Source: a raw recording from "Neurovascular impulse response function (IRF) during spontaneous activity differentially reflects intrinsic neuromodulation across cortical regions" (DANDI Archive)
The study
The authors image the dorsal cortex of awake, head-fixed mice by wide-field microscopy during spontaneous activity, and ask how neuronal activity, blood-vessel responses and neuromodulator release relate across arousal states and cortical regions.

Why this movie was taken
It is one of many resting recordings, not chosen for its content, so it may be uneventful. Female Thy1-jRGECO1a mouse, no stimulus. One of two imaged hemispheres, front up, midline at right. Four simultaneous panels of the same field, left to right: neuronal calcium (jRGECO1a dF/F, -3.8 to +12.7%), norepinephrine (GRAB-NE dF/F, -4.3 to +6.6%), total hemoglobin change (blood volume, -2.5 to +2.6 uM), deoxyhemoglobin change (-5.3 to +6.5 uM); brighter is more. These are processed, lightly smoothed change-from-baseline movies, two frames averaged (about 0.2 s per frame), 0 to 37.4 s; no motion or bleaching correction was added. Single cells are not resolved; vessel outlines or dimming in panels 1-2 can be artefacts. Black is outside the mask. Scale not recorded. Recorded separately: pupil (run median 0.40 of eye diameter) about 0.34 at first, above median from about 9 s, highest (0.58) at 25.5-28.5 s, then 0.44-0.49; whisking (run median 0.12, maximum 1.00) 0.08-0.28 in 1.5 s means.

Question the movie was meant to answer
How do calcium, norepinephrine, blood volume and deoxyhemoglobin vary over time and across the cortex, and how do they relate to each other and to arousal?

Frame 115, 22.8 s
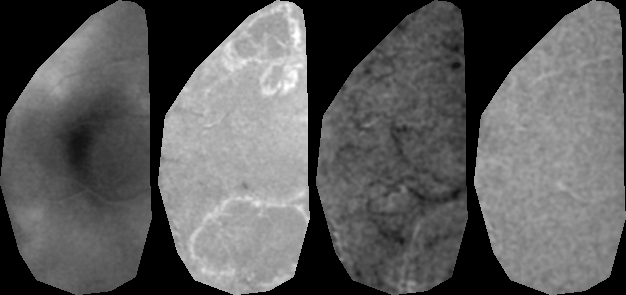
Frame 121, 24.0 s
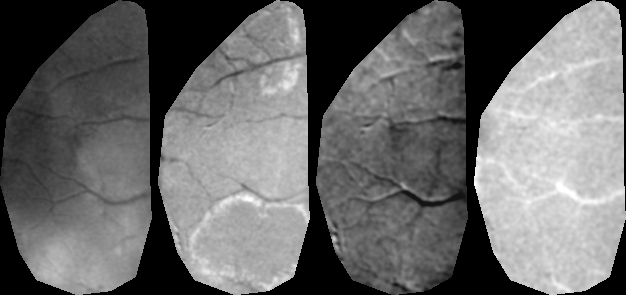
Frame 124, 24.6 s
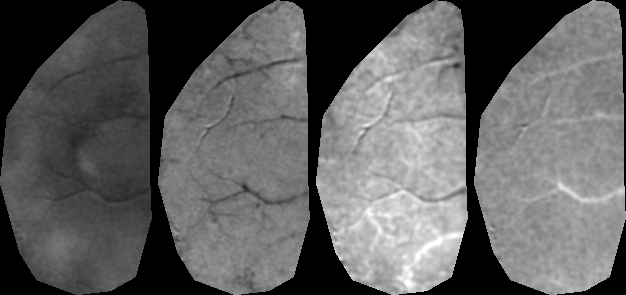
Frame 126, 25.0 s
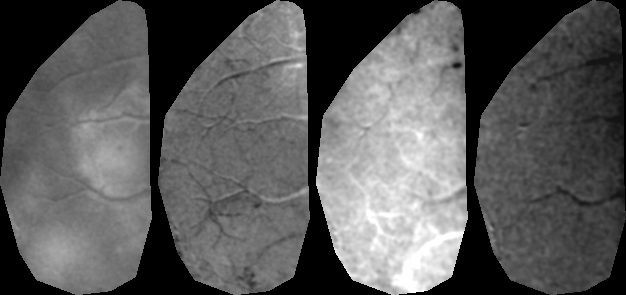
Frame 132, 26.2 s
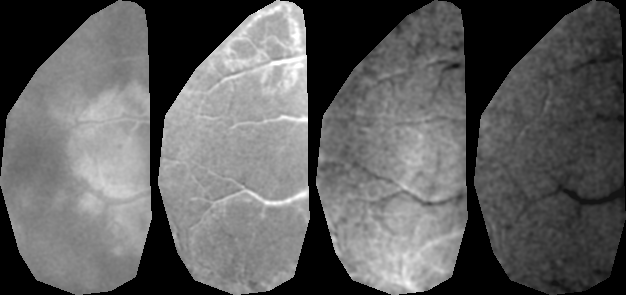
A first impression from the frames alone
Two hemisphere-wide deoxyhemoglobin surges are not explained by low blood volume alone. The frames show deoxyhemoglobin climbing everywhere to highs near 24.0 and 30.8 s, while calcium is low, and reversing rapidly each time. At 13.8 and 16.0 s blood volume is comparably low but deoxyhemoglobin stays close to baseline, although neurons are as active or more active. More oxygen use by neurons is therefore a poor explanation. Inference: flow velocity, breathing or cardiac output may drop when an activity bout ends, without a matching extra volume loss. Both surges end in a broad refilling, possibly a systemic recovery or an oxygen-sensitive dilation.

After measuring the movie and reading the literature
Hemisphere-wide deoxygenation surges as activity falls
In one mouse, as a burst of cortical activity and whisking died down, oxygen-poor hemoglobin rose almost simultaneously over the whole imaged hemisphere (four of four large surges), more than the blood-volume record predicts; the cause is untested, because breathing and blood flow were not recorded.

What could not be tested comes first: breathing, flow velocity, heart rate and arterial saturation were not recorded, and the optical pathlength cannot be changed here. The cause is therefore inference.

What is seen: twice in this recording, deoxyhemoglobin (HbR) climbs over the whole hemisphere, to 4.15 uM at 24.2 s and 5.6 uM at 31.0 s, from about -0.6 uM at 13-16 s. The first reader's contrast holds: at nearly matched total hemoglobin (HbT), HbR averages -0.81 uM in the active period and +3.72 uM around the surges. Neither whole-mask nor regional HbT history predicts this (block CV r -0.10, and -0.29 to 0.33). At matched low HbT, HbR is higher when calcium is low in 6 of 6 movies.

The claim must be narrowed. Over six movies, HbT falls in 18 of 18 HbR rises, and by less than 0.5 uM in only 3: surge 1 here and two on another run of the same mouse. Surge 2 here came with a 1.46 uM fall from its trough. In the three other mice, HbR rises came with larger HbT falls and little calcium change, so volume loss may explain much of those. 'More than volume predicts' is supported in this mouse; 'without volume loss' is not general.

What kind of event: HbR is 94-97% one global signal in 6 of 6 movies, and here the surges cross half-height within 0.12-0.27 s across the hemisphere. Local coupling is ordinary, -0.10 uM per % calcium about 1.4 s later, against a global slope six times steeper without lag. In surge 1, regions whose calcium barely changed gained as much HbR as the rest; the other three large surges show moderate regional dependence. Whisking is anticorrelated with HbR in 5 of 5 movies with a record. I infer a shared, behaviour-linked drop in oxygen delivery, about 50%. Vein contrast weakly favours flow, but breathing is known to change cortical oxygenation within seconds in awake mice, which makes this a new case of a known kind.

Could processing make it? Two-frame averaging and 1.5 px smoothing cannot create seconds-long, hemisphere-wide surges. Block averaging raises the apparent global share by removing pixel noise. Spectral unmixing at 525 and 625 nm could contribute through depth mismatch. The excerpt, 37 of about 600 s chosen for varying pupil, may over-represent such events, so no rate is claimed. Only one hemisphere is shown. Norepinephrine mirrors HbT at zero lag, so its role is unsafe.

Deciding test: respiration, flow and arterial saturation recorded together.

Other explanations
1) End of ordinary local hyperemia as main cause: about 20%. For: calcium alone predicts HbR (block CV r 0.69 in main); regional slopes have the right sign and lag. Against: local slope 6 times too small, near-uniformity, no global lag.
2) Optical or unmixing effect: about 20%, not testable here. HbT depends on 525 nm, HbR on 625 nm; they may sample different depths, so a deep volume change could be missed. A uniform 625 nm lamp change is unlikely: veins stand out and whisking covaries. Calcium could be contaminated: vessel slopes on HbR were 0.00, -0.41 and +0.17 %/uM in three movies.
3) Norepinephrine constriction: about 10%. For: NE rose in 14 of 18 HbR rises; HbT+NE predicts well (r 0.87 from other6). Against: in 3 of the 4 large surges NE fell (-0.33 to -0.68); and NE mirrors HbT at 0-0.2 s lag (r -0.70 to -0.81 in three movies), so it may be leakage.
4) HbT history with a fixed delay: disfavoured in main. Whole-mask block CV r -0.10; eight regional histories r -0.29 to 0.33, predicting 2.11, -0.11 and 1.07 uM for measured -0.60, 3.85 and 5.20 uM. The same regional fit does find the relation in other2 and other4 (mean r 0.52, 0.56), where volume loss may explain much of the rise.
5) More neuronal oxygen use: disfavoured, calcium is low. 6) Motion: disfavoured.

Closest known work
Nearest: PMC6893036 (opened): in awake mice, breathing-rate fluctuations change arterial and cortical oxygenation within seconds, independently of dilation. Same: global, behaviour-linked oxygenation not set by blood volume. Differs: mainly oxygenation increases with locomotion. Left as new: the falling phase as synchronous HbR surges at calcium troughs, 4 events in one mouse.
PMC4922613 (opened): local plus global hemodynamics, the global part correlated with pupil; 530 nm, visual cortex, no HbR.
PMC10592480 (opened): same mouse line; uses HbT rather than HbR; names breathing, pressure and flow as possible influences; no HbR surges in the passages read.
PMC8802326 (opened): review; respiration confounds oxygen-sensitive measures.
PMC11177117 (opened): the method.
PMC5206542: not available.

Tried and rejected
HbT history as sole predictor, whole-mask and regional: fails in main, partly works in other mice. 'Constant blood volume' as a general claim: rejected, HbT falls in 18 of 18 rises (some rises share a trough, and one is 2.86 uM by raw means). Travelling origin: rejected, synchronous within 0.3 s in main (the first attempt, a check, was truncated). Motion proxy: not raised. NE as clean predictor: set aside. Pupil level: weak in main (r -0.15); pupil change 1.5 s earlier r -0.87 and -0.80, two movies, 25 autocorrelated bins. Circular-shift p of 0.007 is the minimum attainable and shifts are not independent.

